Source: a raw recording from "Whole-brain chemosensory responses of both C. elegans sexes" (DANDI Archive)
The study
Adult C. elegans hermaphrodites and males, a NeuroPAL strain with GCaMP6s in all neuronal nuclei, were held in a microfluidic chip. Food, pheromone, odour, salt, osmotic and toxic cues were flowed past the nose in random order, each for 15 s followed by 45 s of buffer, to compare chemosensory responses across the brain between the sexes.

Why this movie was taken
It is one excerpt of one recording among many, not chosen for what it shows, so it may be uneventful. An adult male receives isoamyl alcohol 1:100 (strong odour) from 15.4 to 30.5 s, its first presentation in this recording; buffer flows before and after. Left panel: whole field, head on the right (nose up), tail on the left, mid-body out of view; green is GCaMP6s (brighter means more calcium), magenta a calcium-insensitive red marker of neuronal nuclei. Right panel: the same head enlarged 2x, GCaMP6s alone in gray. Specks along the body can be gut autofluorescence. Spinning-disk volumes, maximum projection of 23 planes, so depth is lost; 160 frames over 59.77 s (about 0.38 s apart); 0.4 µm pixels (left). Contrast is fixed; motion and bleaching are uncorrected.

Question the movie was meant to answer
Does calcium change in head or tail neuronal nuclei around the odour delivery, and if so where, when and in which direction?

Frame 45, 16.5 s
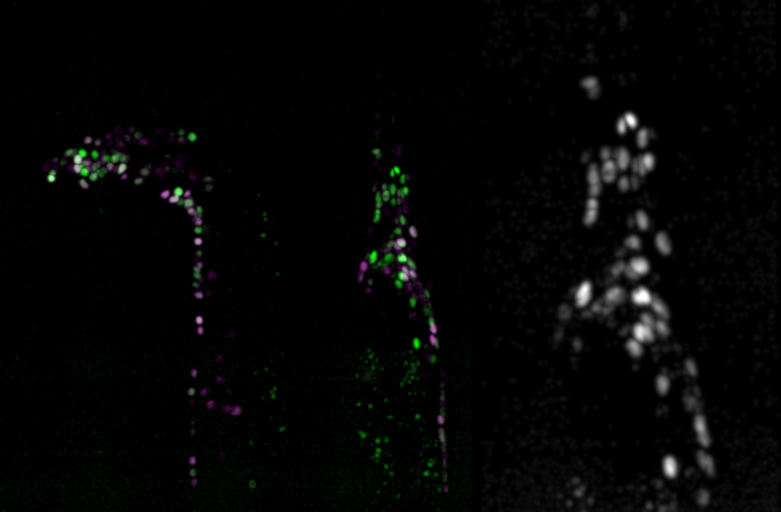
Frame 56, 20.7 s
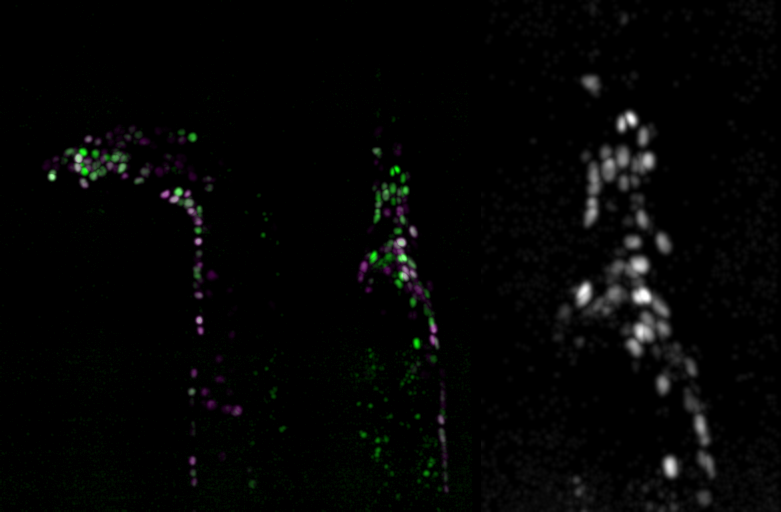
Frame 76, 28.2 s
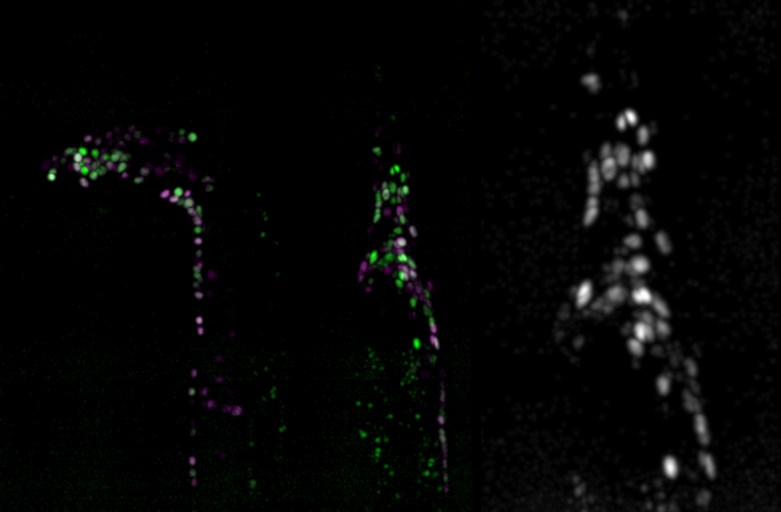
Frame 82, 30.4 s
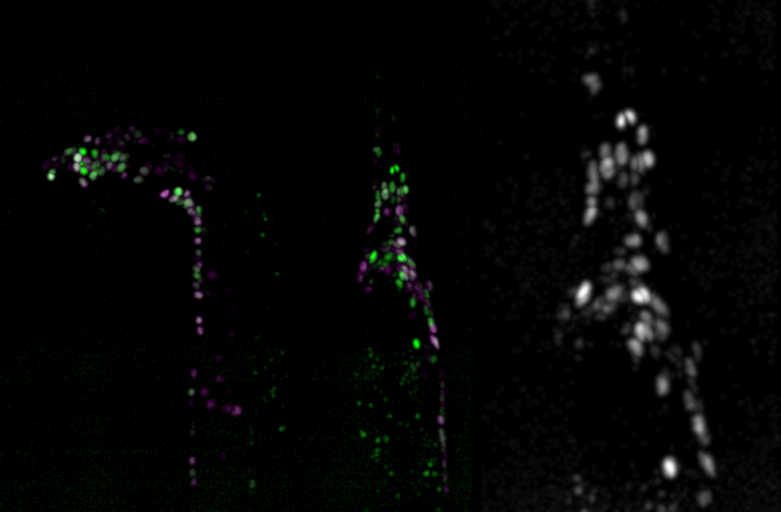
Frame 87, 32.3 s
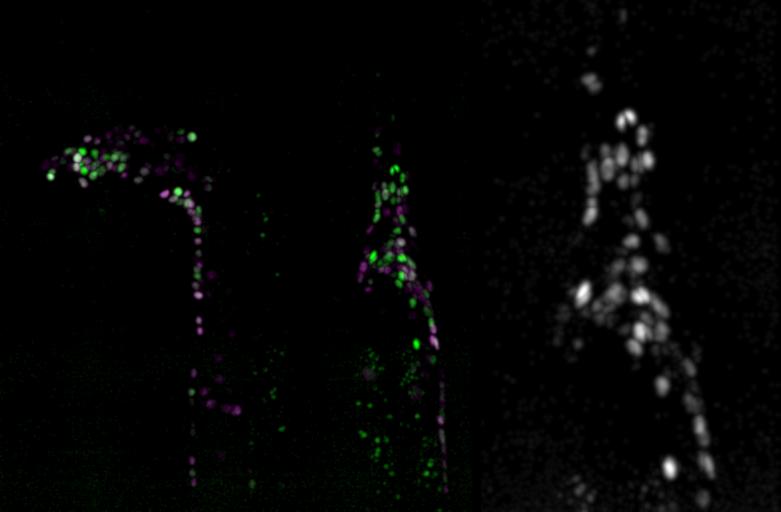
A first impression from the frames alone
Candidate odour-ON pair that does not adapt during the 15 s pulse. Seen: both nuclei are nearly dark until about 16.5 s, about 1 s after delivery, plateau by about 18.5 to 19 s, and are dark again by about 37 to 38 s. One reaches its highest level near 30 s, so there is no visible adaptation. The rise is seven- to twelvefold in the nominal marker and faint in GCaMP. They keep rising or hold while the spontaneous-state cells are already slipping from about 26 s, so they are not simply members of that state. Established: 1% isoamyl alcohol depolarizes AWA and ASH. Inference: a bilateral sensory pair or its partners. The sustained level at a strong dose could report continued aversive drive.

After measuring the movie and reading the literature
A head neuron pair tracks odour and food
Two almost dark nuclei near the front of a male worm's brain light up about one second after a strong odour arrives and fade when it leaves; a similar spot does so clearly in a second odour male and in one male given food extract, only weakly in a third odour male, and not in single worms given sorbitol or copper.

What could not be tested comes first: the cells have no names here, there is one odour pulse per worm, and no buffer-only switch. Cause and identity are therefore inference.

In a restrained male, two nuclei just behind the anterior ganglion are almost dark in buffer. They come on 0.76 s after 1% isoamyl alcohol arrives, reach 13-fold and 8-fold within 3-6 s, and stand at 15-fold and 10-fold as it ends, then return to baseline. The first reader saw this correctly in 2 of 2 nuclei. The first nucleus is isolated and its late rise is small and even; the second's is uneven across the nucleus, so overlap in the depth projection may contribute to it. Projection cannot create the onset in the isolated nucleus, and motion is under one pixel.

The change is in magenta, labelled calcium-insensitive. In 6 of 6 movies magenta nuclei change more than green ones, and the 'GCaMP' panel is green. I infer exchanged channels, although some green nuclei also change several-fold.

The pair does not belong to the spontaneous state in this movie: 3 of 3 state cells rise before odour, while the pair stays dark.

In other worms, clear matches occur in one of two further odour males (975, two adjacent peaks, 12-fold and 11-fold) and in the OP50 male (985, 21-fold and 7-fold), at the same axial level. The other odour male (950) has only one slow 3.5-fold nucleus that tracks 5 of 47 others, so I do not count it as a clear repeat. Sorbitol and copper give no nucleus of at least 5-fold at onset (0 of 2); these are single animals and one is a hermaphrodite. The same rule also finds large steps at other times in four movies, so a step by itself proves little; the argument rests on place, lag and return to baseline together.

The aversive reading is not supported: food extract drives the place at least as strongly, and two aversive cues do not. Non-adaptation is not general, since 975 falls from 14-fold to 6-fold within the pulse.

The nearest paper opened, PMC8600271, shows AWA and ASH excited by 1% isoamyl alcohol; a review reports ADF responding to both E. coli supernatant and 1/100 isoamyl alcohol. BAG responds to 1-octanol and would fit the place from memory. What may be new is only the unnamed, forward-lying pair in males. The source paper was not accessible and probably names this cell. Reading the NeuroPAL name from the deposited volume, with all repeats, would decide it.

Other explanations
1. Marker or optical change: about 0.03. Neighbours move independently, motion under 1 px. Exchanged display channels are likelier (about 0.95).
2. Part of the spontaneous motor state: about 0.1. Against: 3 of 3 state cells in 963 rise 4-7 s before odour while the pair stays dark. For: in 950 the matched cell tracks 5 of 47 others; in 963, 4 of 54 others track the pair at r > 0.9, in 975 1 of 48, in 985 2 of 39.
3. Flow or switching response: about 0.1. Absent in 2 of 2 other cues, one animal each, one of them hermaphrodite; no buffer switch.
4. ASH or another nociceptor: about 0.07. Sorbitol and copper, expected ASH activators (established knowledge), gave nothing of at least 5-fold.
5. NSM: about 0.08. It answers ingested bacterial polymers; a sub-second isoamyl-alcohol lag does not fit well.
6. Interneuron downstream of AWA/AWC: about 0.15; not tested.
7. Slow nuclear sensor makes the plateau: partial at most; decay constants are 2-3 s.
8. Two nuclei merged by projection: possible for shape and late rise of (399,209), not for the isolated (387,212).

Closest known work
Nearest opened: PMC8600271 (passages). Same: 1% isoamyl alcohol excites AWA (also 0.01%) and ASH. Differs: named cells by patch clamp and calcium imaging, no whole brain, no food in the passages read. Left as new: only an unnamed pair with a shared odour and food response in three males.
PMC8045692 (opened, passages). Same: ADF is ON to E. coli supernatant and answers 1/100 isoamyl alcohol; AWA senses isoamyl alcohol; AWB is OFF to both. Differs: ADF also answers copper indirectly; no such pair in males in the passages read. This makes a shared odour and food ON cell already known in kind.
PMC13690342 (opened, passages). Same: whole-network imaging, strong ON in ASH and BAG, spontaneous transitions unrelated to odour. Differs: 1-octanol. It cites Lin et al. 2023, not found and not read.
PMC12425002 (opened, passages): NSM and ingested bacteria. Differs: feeding, no odour.
PMC13013886 (abstract only): male AWA and volatile pheromone. Differs: a different cue.

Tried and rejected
- Magenta full scale taken as 255 at first; it is 165. Checks superseded by 16-18.
- Population event histogram and quiet-baseline step counts: too many spontaneous steps to prove locking.
- Fixed-rule scan with pseudo-onsets: separates odour/food from sorbitol/copper at 5-fold, but also fires at other times and, at 3-fold, at onset in the copper worm (one nucleus in the lateral ganglion), and misses 950's cell at 5-fold.
- Earlier statement of '3 of 3' equal repeats withdrawn because of 950.
- Other ON nuclei, e.g. (400,251), (418,289) in 963, and OFF cells, e.g. (390,254), seen in traces, not matched across animals.
- Naming by atlas: no coordinates found in PMC9145532. PMC12637446 gave only reference-list hits. A check failed on a missing module.

